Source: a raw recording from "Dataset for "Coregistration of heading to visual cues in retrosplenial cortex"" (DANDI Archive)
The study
The authors image calcium activity in the posterior dysgranular retrosplenial cortex of awake, head-fixed mice inside a round, air-floated chamber with visual cues on its wall, to study how this cortex aligns the sense of heading with visual landmarks. They record local excitatory neurons, or axons arriving from the anterodorsal thalamus or higher visual areas.

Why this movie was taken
It is one of many recordings, here of axons from higher visual areas AM/PM in female mouse SKKS103 (Slc17a7-Cre, AAV-flex-GCaMP7b injected in AM/PM). Brightening reports calcium rises from firing; stray labelled cell bodies or dendrites may show. A motor turns the chamber (first rotation block). Heading drifts slowly from 89° to about 103° in the first 13.5 s, then turns steadily at about 20°/s from about 18 s; full turns end at 33.5 and 51.8 s. Cue positions are not recorded. Left: fluorescence; right: dF/F against each pixel's 25th percentile. Two-photon, 1.09 µm pixels, 150 frames over 59.6 s, four raw frames averaged per frame. Sideways motion was corrected by rigid shifts; focus shifts remain and can change the whole field suddenly. This is an excerpt, and its orientation may be rotated or mirrored.

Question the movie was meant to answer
Does calcium activity in these axons change as the chamber turns, where, and does any change relate to heading?

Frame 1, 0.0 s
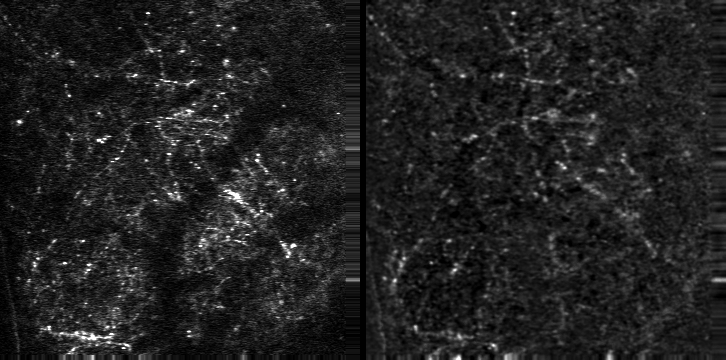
Excitatory neurons in the higher visual areas AM and PM send these axons into retrosplenial cortex, where visual landmarks must be reconciled with an internal sense of heading. Each axon is a thin cable strung with varicosities, the probable release sites. Spikes open calcium channels there, and GCaMP7b brightens as calcium enters, then fades over roughly a second or more, so brief bursts appear smeared in time. GCaMP7b also glows at rest, which is why the left view shows beaded strands crossing the field and denser mottled patches of neuropil, even where axons may be silent. The dark winding gaps between patches are probably blood vessels or their shadows.

As the motor turns the mouse, cues sweep across its visual field. Axons tuned to a cue should fire when it enters their receptive fields and repeat at the same heading on each turn; motion, arousal or focus shifts need not repeat this way.

At 0 s the chamber is near 89° and barely drifting. Activity looks sparse: dF/F is low over most of the field, and only scattered boutons and a few beaded stretches sit modestly above their own baseline. Beads raised along one strand probably share an axon's spikes. This is the slow-drift reference for the coming rotation.

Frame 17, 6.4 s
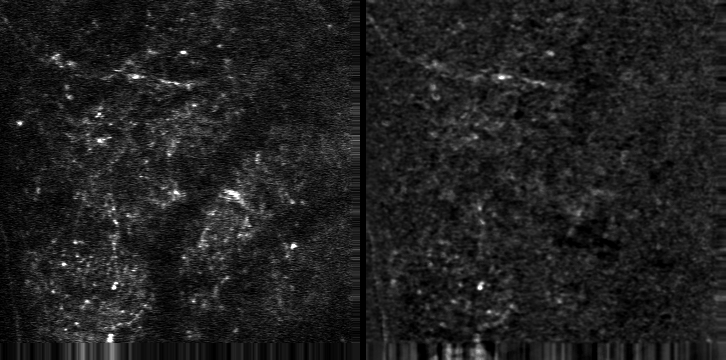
The imaging plane probably moved through the tissue between 1.2 and 2.0 s, so most of this change need not be firing. Many beaded strands in the upper and central neuropil fade together as the whole field blurs and shifts. When sharpness returns by 3.2 s, partly different boutons are in view, and most of the earlier set is still missing at 6.4 s. Separate axons falling silent would not be expected to do this in step with tissue displacement. That weakens the earlier reading of the strands raised at 0 s as spiking: they may simply have been better in focus.

One axon-like strand across the upper neuropil is the better candidate for activity. Its brightest varicosity and the stretch beside it stand out at 3.2 and 4.4 s, soften at 5.2 s as the field blurs again, and are strong at 6.4 s. A vertical row of beads also emerges near the lower patch, by firing or by entering focus. Heading has drifted only a few degrees, so neither change can yet be tied to heading.

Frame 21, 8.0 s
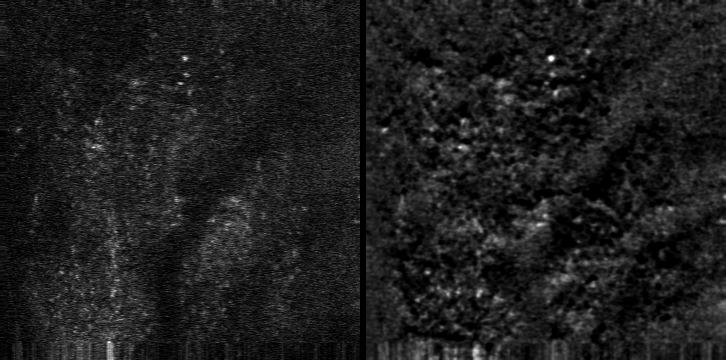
The brain has probably jolted sideways, carrying labelled axons off the pixels they usually occupy, so this interval gives little evidence of altered firing. Through 7.2 s the upper strand and its brightest varicosity stay raised. By 7.6 s the same axons lie roughly 5–7 µm from their earlier positions and the strand has smeared. By 8.0 s a similar displacement persists and blur hides the strand and most boutons of the lower patch; the tissue was probably still moving while frames were averaged, and an added change of depth is possible. The curved rim of the neighbouring patch and the vessel-like gaps leave matching edges in dF/F, as expected when fixed anatomy is displaced.

The strand's loss therefore says nothing about when its calcium fell. A bouton just above it stays compact at 8.0 s and stands out in dF/F, but it was already bright in fluorescence beforehand. It has moved onto normally dark pixels, so its apparent rise is not evidence of firing.

A body movement by the mouse could cause such a jolt, but none is recorded here. Heading is still only drifting, so no tuning can be inferred.

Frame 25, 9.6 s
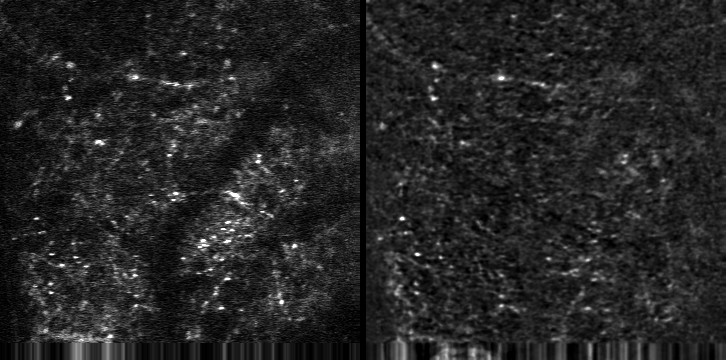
The cortex probably lurches sideways and then returns, so axons leave their usual pixels and come back without needing to fire. At 8.4 s the whole scene, dense patch and vessel-like gaps included, lies roughly 35 µm from its usual place; at 8.8 s the gap is about 25 µm, and by 9.2 s about 3 µm, though still blurred. By 9.6 s the tissue is within about 2 µm and sharp boutons crowd both lower neuropil patches. The same anatomy can be recognised throughout, so sideways motion explains the broad dF/F bands, although blur could hide a smaller depth change. Hundreds of axons need not have fired: most boutons at 9.6 s are bright in fluorescence but close to baseline in dF/F, so their brightness probably reflects resting GCaMP7b or sustained calcium.

The upper strand and its brightest varicosity, by contrast, are raised again among sharp neighbours near baseline. Firing is plausible, though a small depth difference could still favour it. A short row of boutons toward one end of the strand is also raised.

The compact bouton above the strand remains visible in fluorescence but loses its dF/F prominence as it returns to its usual pixels. Heading is still only drifting, so no tuning can be inferred.

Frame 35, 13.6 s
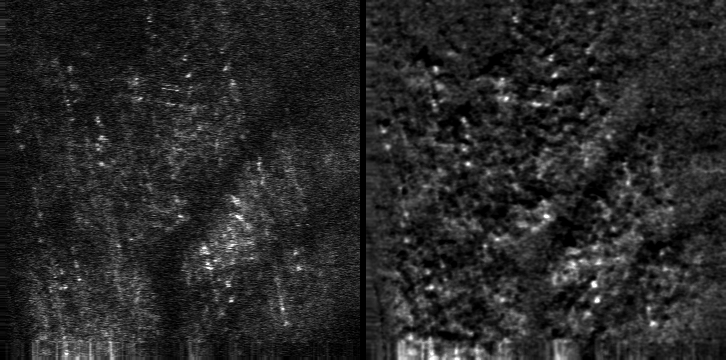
The upper axon stays the best candidate for raised calcium until about 13.2 s, while the brain rocks sideways by a few micrometres. The tissue lies about 3–4 µm out of place at 10.4, 11.6, 12.0 and 13.2 s, but close to its usual position at 10.8 and 12.4 s. That alternation explains most of the flicker: an arching strand in the right-hand neuropil is clear in dF/F at 10.4 and 11.6 s but fainter at 10.8 s because displaced processes light up normally dark pixels. Followed in place, the upper varicosity keeps nearly the same fluorescence from 9.6 to 13.2 s, so its strand's apparent dip at 10.8 s is no sign of a pause in spiking. Steady calcium, steady resting GCaMP7b or a favourable depth would all look like this. The bouton heading the short row near this axon is prominent at 12.4 and 12.8 s, but comparably bright in fluorescence at 10.8–11.2 s.

By 13.6 s boutons repeat in columns and the upper strand splits into stacked copies, so the tissue probably moved by some 15–20 µm while frames were being averaged. Patchy dF/F bordered by vessel-like gaps fits displacement better than a neuropil-wide burst. The slow drift ends around now, so chamber motion or the mouse bracing are possible causes, but neither shows heading tuning.

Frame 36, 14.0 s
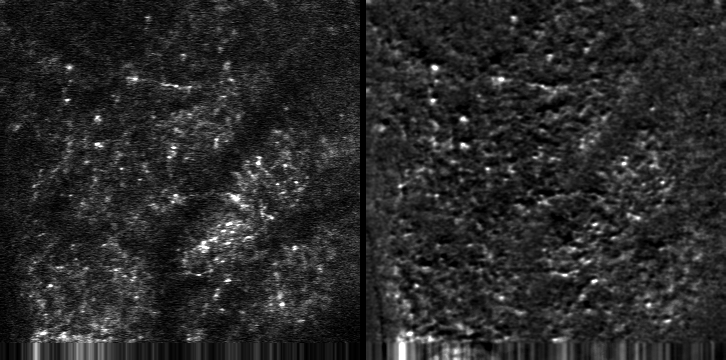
The cortex has probably steadied after the jolt, so its axons again appear as single processes, though the tissue is still about 3–4 µm out of place. The upper strand has rejoined from stacked copies into one line running from its varicosity, and the smeared columns of boutons have become discrete beads. The cloudy dF/F rise across the neuropil patches vanished within 0.4 s, faster than GCaMP7b would be expected to fade after a widespread burst. That supports the earlier reading of displacement rather than firing.

The remaining offset makes dF/F unreliable here: many small beads have dark edges beside them because each lies next to its usual pixels. The upper strand and its varicosity are also bright in fluorescence, so they stay candidates for raised calcium. The short row of boutons beyond one end and a short curved process at the lower edge of the right-hand patch are weaker candidates, because displacement alone could raise them. Steady turning has not begun, so nothing here yet shows heading tuning.

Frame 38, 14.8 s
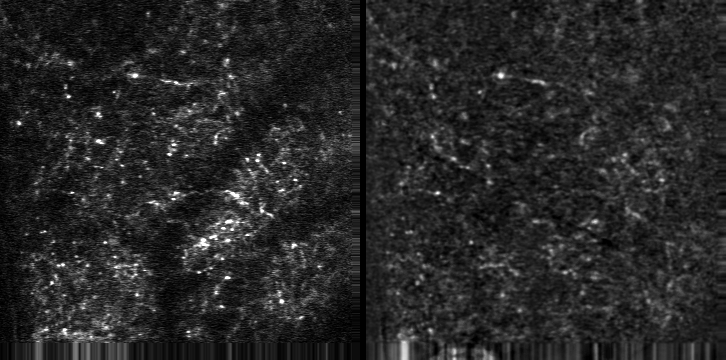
The cortex has probably settled back close to its baseline alignment, so dF/F now isolates a few axons from tissue displacement. Another brief blur at 14.4 s nearly dissolves the upper strand. By 14.8 s boutons are crisp again, and the dark edges that flanked them at 14.0 s are largely gone.

In this cleaner view the upper axon's varicosity and adjoining stretch still stand above neighbours near baseline, strengthening the case for calcium entry, though a slight depth difference remains possible. A sinuous, beaded process in the left-hand neuropil is newly prominent. Beads raised together along it could share one axon's spikes, but it emerged as focus returned and may simply have entered the plane.

The short row of boutons beyond the strand has lost most of its dF/F rise while several remain visible in fluorescence, so my last note probably mistook tissue offset for possible activity there. Steady turning has not begun, so this cannot test heading tuning.

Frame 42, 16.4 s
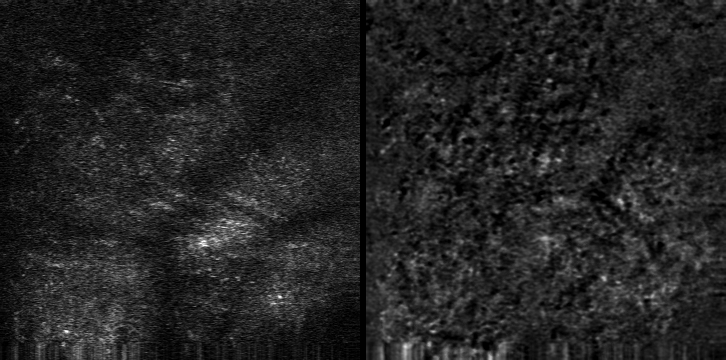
The cortex probably moves out of alignment in stages, ending in a large displacement that hides most axons before steady turning begins. Boutons smear at 15.2 s, the lower neuropil softens at 15.6 s, and boutons stretch into short columns at 16.0 s, as when tissue moves during frame averaging. By 16.4 s little but diffuse neuropil glow remains, and dF/F is peppered with dark spots. Simultaneous silencing of so many axons is unlikely, and a calcium signal should fade more slowly. More likely, boutons have left the pixels they normally occupy, pulling those pixels below baseline.

The upper axon's varicosity stays raised through 16.0 s while its neighbours blur, so calcium entry remains plausible, but its loss at 16.4 s cannot be read as the end of firing. The sinuous process in the left-hand neuropil breaks up as sharpness falls, leaving its earlier rise unconfirmed. The mouse may be bracing as the motor accelerates, but neither is recorded here.

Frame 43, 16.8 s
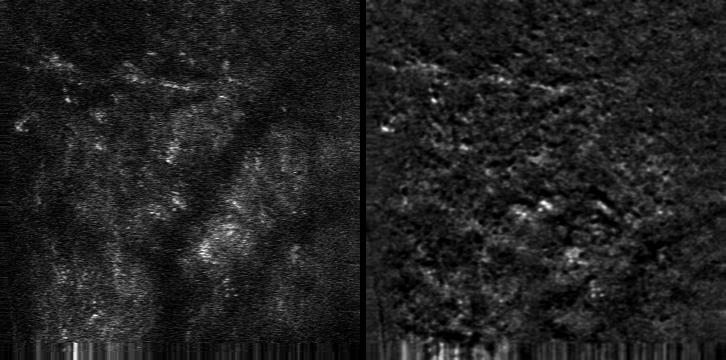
The cortex probably swings part of the way back, so labelled axons reappear within 0.4 s without needing to fire together. Beaded processes and the dark, vessel-like gap between the central and right-hand neuropil patches return along with the boutons, supporting the earlier view that their loss at 16.4 s was displacement rather than silencing.

The tissue has not settled. The upper neuropil lies about 3–5 µm out of place and the middle of the field about 7–9 µm, so it was probably still moving sideways while the frame was scanned. Some boutons in the lower neuropil repeat as short columns, and the brightest dF/F clusters lie beside the gap. A short oblique process there is flanked by dark bands, as when a structure sits beside its usual pixels. These rises are therefore poor evidence of calcium entry.

What is probably the upper axon is again a beaded line, only modestly raised in dF/F. Its return fits recovering alignment and sharpness, and continued calcium elevation cannot be judged here. Steady turning has still not begun, so heading tuning remains untested.

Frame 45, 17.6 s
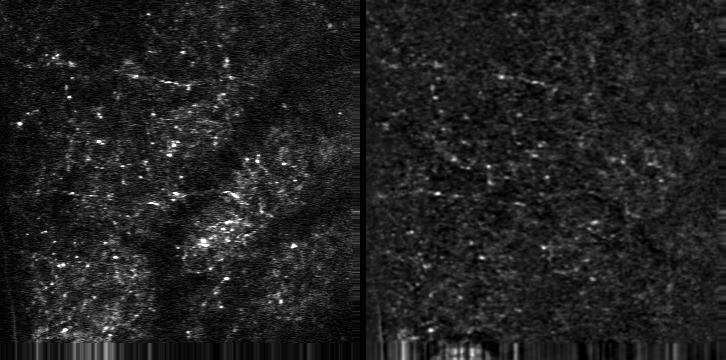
The cortex has probably settled back near its usual depth just before steady turning, giving a fairly clean pre-rotation view of the axons. Boutons crowd the neuropil again by 17.2 s, though the upper strand is still doubled into two parallel lines, suggesting residual movement during averaging; by 17.6 s it is single. The bright clusters beside the vessel-like gap and their dark bands are gone within 0.4 s, supporting the earlier reading of displacement rather than calcium entry.

Most boutons are bright in fluorescence but near baseline in dF/F, so their return needs no shared burst. The upper axon's varicosity and adjoining beads are raised again, as is a chain of beads in the left-hand neuropil, probably the sinuous process seen at 14.8 s. Their reappearance with each refocusing fits sustained or repeated firing, but equally axons sampled best at this exact depth. Both predate steady rotation, so neither can yet be attributed to it.

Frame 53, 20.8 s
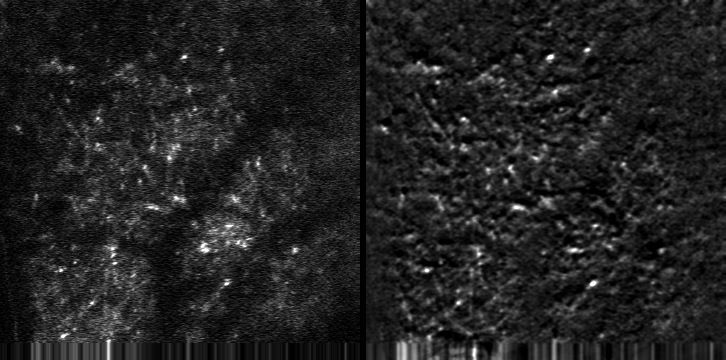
The cortex probably shifts to a slightly different depth as steady turning begins, so a partly new set of axons is sampled just as cues start sweeping past. The upper strand loses about half its fluorescence contrast within 0.4 s, by 18.0 s, and stays faint through 20.4 s although many boutons are sharp; it can still be traced, so it has not left the plane altogether. A dark band along the vessel-like gap appears in dF/F at the same time, and many boutons gain as others fade. A change of depth therefore explains the weakening better than rotation silencing the axon, although falling calcium could contribute.

A short oblique process in the left-hand neuropil is a new candidate for calcium entry: it is clear at 19.2 s, strongest at 19.6 s and weaker at 20.4 s. A bouton cluster in the right-hand patch is raised from 18.8 to 19.6 s, then softens. Either could reflect a passing cue or the new plane; recurrence at this heading next turn would favour tuning.

By 20.8 s the tissue lies about 5 µm sideways of its usual position. That, with blur, accounts for the dark-edged dF/F across the neuropil, after roughly 55° of turning.

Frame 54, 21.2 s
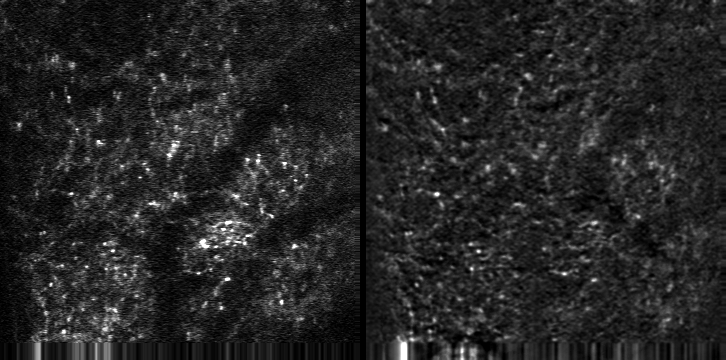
The cortex has probably swung back to within about 2 µm of its usual position about 60° into the turn, so labelled axons are sharp again without needing to fire together. Boutons crowd the lower and right-hand neuropil in fluorescence, yet most are close to baseline in dF/F. Two compact boutons in the upper neuropil, prominent in dF/F at 20.8 s, lose that prominence within 0.4 s, but both remain visible in fluorescence. They had been carried onto normally dark pixels by the sideways displacement, so neither their rise nor their fall reports calcium.

Alignment is still imperfect: a hazy rise borders the vessel-like gap, which remains dark in dF/F, and the dense central patch shows fine stacked streaks. The upper strand remains weak, so its activity during turning is still uncertain.

The oblique process in the left-hand neuropil is still faintly raised, and boutons in the right-hand patch are modestly raised again. Calcium entry is possible in both, but a change of plane could explain either, and only the next turn can test heading tuning.

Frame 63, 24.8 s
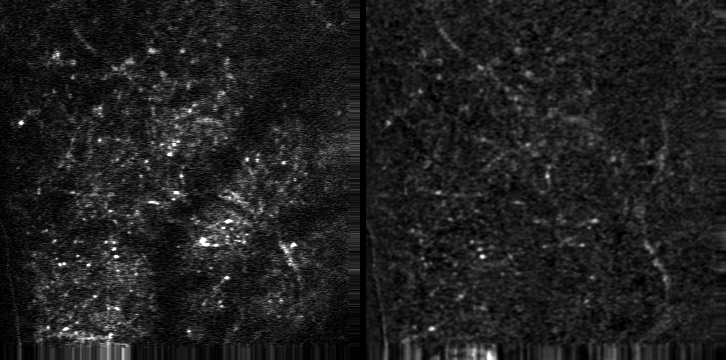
The cortex probably passes through several depths over about 70° of turning, so different processes enter view while cues sweep past. At 21.6 s boutons sharpen with the tissue back within about 1 µm sideways, but a dark vessel-like line in dF/F suggests that the plane still differs from its usual depth. By 22.4 s that line has weakened and a long arching axon stands out across the central neuropil. Its beads rise together, which fits shared spiking, but it emerged as the plane was changing and broke up with the blur that peaks at 24.0 s.

At 24.8 s a sinuous process in the right-hand neuropil and thinner ones elsewhere appear together. They look smoother than the beaded axons and could be stray dendrites or unbranched axon stretches at a new depth; their joint arrival after the blur, as about as many structures dim as brighten, argues against a cue response.

Right-hand boutons raised through 23.2 s are near baseline at 24.8 s although several remain visible in fluorescence. Falling calcium is possible, but so is sampling them off-centre; the next turn must decide.

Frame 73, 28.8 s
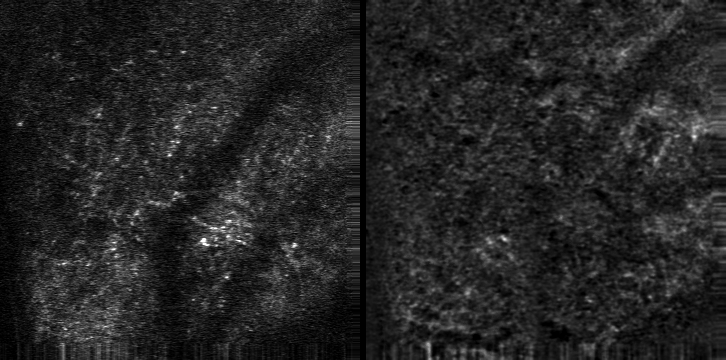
For about 2 s, the cortex probably stays near one depth, giving the best view so far of individual axons during turning. The smooth processes in the right-hand neuropil are lost by 25.6 s while boutons sharpen, supporting the earlier reading that displacement revealed them.

An oblique axon in the dense patch beside the vessel-like gap is the strongest candidate for firing. Beads are already raised at 25.6 s, a line forms by 26.0 s, and it persists through 28.0 s, weaker at 27.6 s. A short bouton nearby stays raised throughout, so gross refocusing explains the axon's rise less easily, although a slight tilt or depth change could. Two thin processes cross in the left-hand neuropil by 27.6 s; one shows a longer stretch at 28.0 s. Spiking or a small plane shift could produce this.

By 28.8 s, blur and cloudy dF/F indicate displacement, so the axons' disappearance is not evidence of silencing. If they are heading-tuned, they should rise again around 44–46 s.

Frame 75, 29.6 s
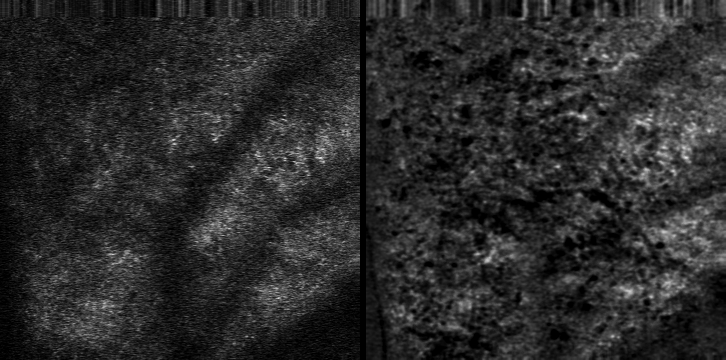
The cortex probably swings further out of its usual plane about 230° into the turn, in two steps. At 29.2 s the boutons beside the vessel-like gap smear but remain recognisable. By 29.6 s almost all have dissolved into diffuse neuropil glow, and the blank margin left by motion correction has switched from the bottom edge to the top, so the tissue probably also moved sideways, abruptly.

The right-hand neuropil now shows broad dF/F rises, but these are poor evidence of a cue-driven burst. They are divided by a second vessel-like gap that has become much clearer, while small dark holes pepper the dense patch and upper neuropil, as when boutons leave pixels they usually occupy. The same pattern appeared at 16.4 s, before steady turning. Some firing in out-of-focus axons cannot be excluded.

The oblique axon cannot be followed here, so when its calcium fell remains unknown.

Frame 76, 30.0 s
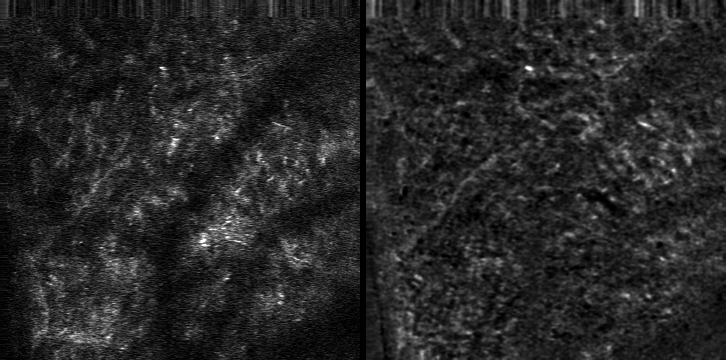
The cortex probably swings part of the way back toward its usual depth about 240° into the turn, so some axons and boutons become resolvable again. The broad dF/F rises across the right-hand neuropil collapse within 0.4 s and most of the small dark holes fill in. That is quick for GCaMP7b decay after a widespread burst and supports the displacement reading of 29.6 s.

The return is incomplete: the blank margin stays at the top, much of the tissue is still 1–2 µm out of place, and a dark segment remains along the vessel-like gap. A compact bouton in the upper neuropil now stands out in dF/F, but it was already visible in fluorescence through much of 21–28 s, so part of its rise probably comes from lying beside its usual pixels. A short oblique process in the right-hand patch and a long, faint process arching through the left-hand neuropil also stand out. Calcium entry is possible in each, but they may simply lie at this intermediate depth; recurrence near 48 s would favour tuning.

The dense patch is bright in fluorescence but near baseline in dF/F. Its oblique axon is no longer clearly raised, which fits calcium decay or imperfect alignment.

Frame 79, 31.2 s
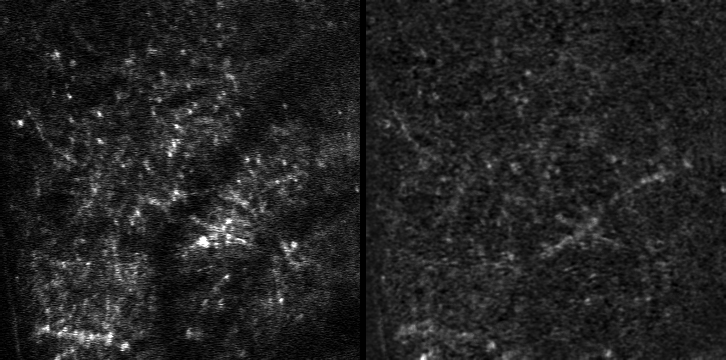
The cortex probably settles back near its usual depth about 260° into the turn, so individual axons can be judged again. Boutons smear into columns at 30.4 s, then become compact by 31.2 s, most near baseline in dF/F. The short right-hand process seen at 30.0 s is lost within 0.4 s, which favours an intermediate-depth explanation over calcium decay. The upper bouton fades sharply in dF/F but stays visible in fluorescence, so realignment explains much of its change. The left-hand arching process fades more gradually.

An oblique process in the dense patch, probably the axon followed until 28.0 s, is hazy at 30.4 s and linear by 30.8 s. By 31.2 s finer processes cross it, and a line in similar alignment extends into the right-hand neuropil, perhaps the same axon. Continued or renewed firing is plausible, but its return with focus means depth could select it. If it stayed active throughout, its response would span about 110° of heading, too broad for a brief response to one cue. A thin process near the left edge also emerges; recurrence near 49–50 s would test both.

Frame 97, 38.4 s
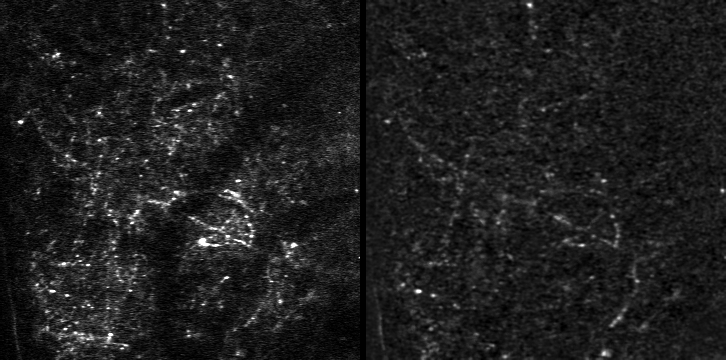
The cortex is much steadier in these sampled frames, so axons can be followed through roughly 140° and into the second turn. In the dense patch, the hazy line at 31.2 s resolves into two crossing axons with a short beaded process alongside. They stay raised through 37.2 s, spanning far too much heading for a brief cue response. Sustained firing is possible, but earlier blurred frames would also lower their baseline and make them look active whenever sharp.

The rising axon and the line aligned with it in the right-hand neuropil are both weak by 38.4 s while neighbours stay crisp. That fits calcium falling in one axon, though a slight tilt remains possible.

A curved process below the patch shows only its lower end at 37.2 s, then a longer stretch at 38.4 s. Spikes travel much faster, so this is probably drift or growing calcium signal, not propagation. The headings of the 19–20 s candidates have now returned without clear recurrence, leaving tuning unsupported.

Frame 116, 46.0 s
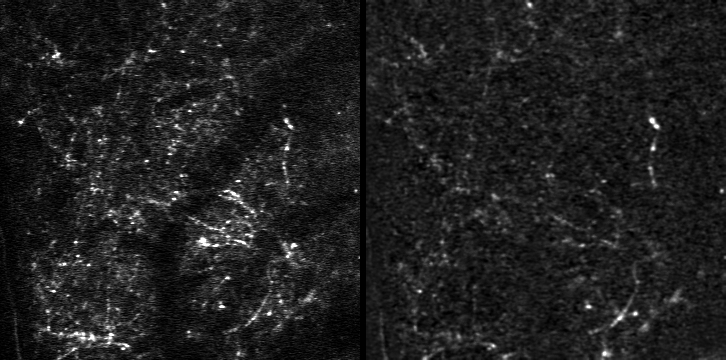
One axon in the right-hand neuropil now gives the clearest single-axon evidence for firing so far. At 38.4 s it is not visible; it is faint at 39.2 s, and by 39.6 s two adjacent varicosities and several beads along one strand are bright in both fluorescence and dF/F, while neighbouring boutons stay crisp and in place. Spikes travelling along one axon would load its boutons with calcium together like this, whereas refocusing should alter neighbours too. A bead on the curved process below the dense patch steps up in the same frames, perhaps the same axon or a shared drive. A slight local tilt remains possible.

The strand stays bright through 46.0 s, longer than GCaMP7b should glow after a brief burst, so the axon may be firing repeatedly. Its varicosities sit at the display ceiling, which would hide fluctuations above it. The elevation spans roughly 125° of turning, broad for a single cue, and the same spots were dark at matching headings on the first turn, about 21–28 s. Arousal or another non-heading drive is therefore equally plausible.

The oblique axon in the dense patch stays modestly raised but shows no distinct increase at 44–46 s, so its predicted heading response is not supported.

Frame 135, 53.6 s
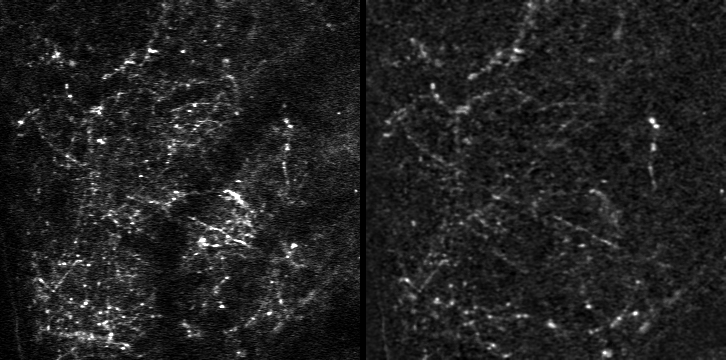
Many axons in the left-hand and lower-left neuropil probably gain calcium together, in the movie's broadest coordinated change. From 46.8 s beads brighten along several processes and across many boutons, several-fold by 48.8 s, and most of that rise remains at 53.6 s. The tissue stays sharp and aligned to within about 1 µm, and brightening spots outnumber dimming ones about five to one, whereas earlier plane changes were more evenly mixed. Firing explains this better than a focus shift, though depth changes of a few micrometres can alter bouton brightness (PMC7318612) and cannot be excluded.

The rise begins near a heading of 0°. The first pass through that heading fell in blurred frames at about 29–30 s, but these boutons were at baseline once the view cleared by 31.6 s. This time they stay raised for over 5 s, so a simple heading response is unlikely; arousal or movement could drive them.

A long oblique axon in the central neuropil emerges by 48.0 s, is longest at 51.2–52.4 s and has largely faded by 53.6 s. A curved process capping the dense patch is raised by 49.2 s and persists. However, the patch's oblique axon and the lower beads of the bright right-hand axon weaken together at about 52–53 s and recover, suggesting slight tilt. The right-hand varicosities have stayed bright through about 270° of turning, arguing against narrow heading tuning.

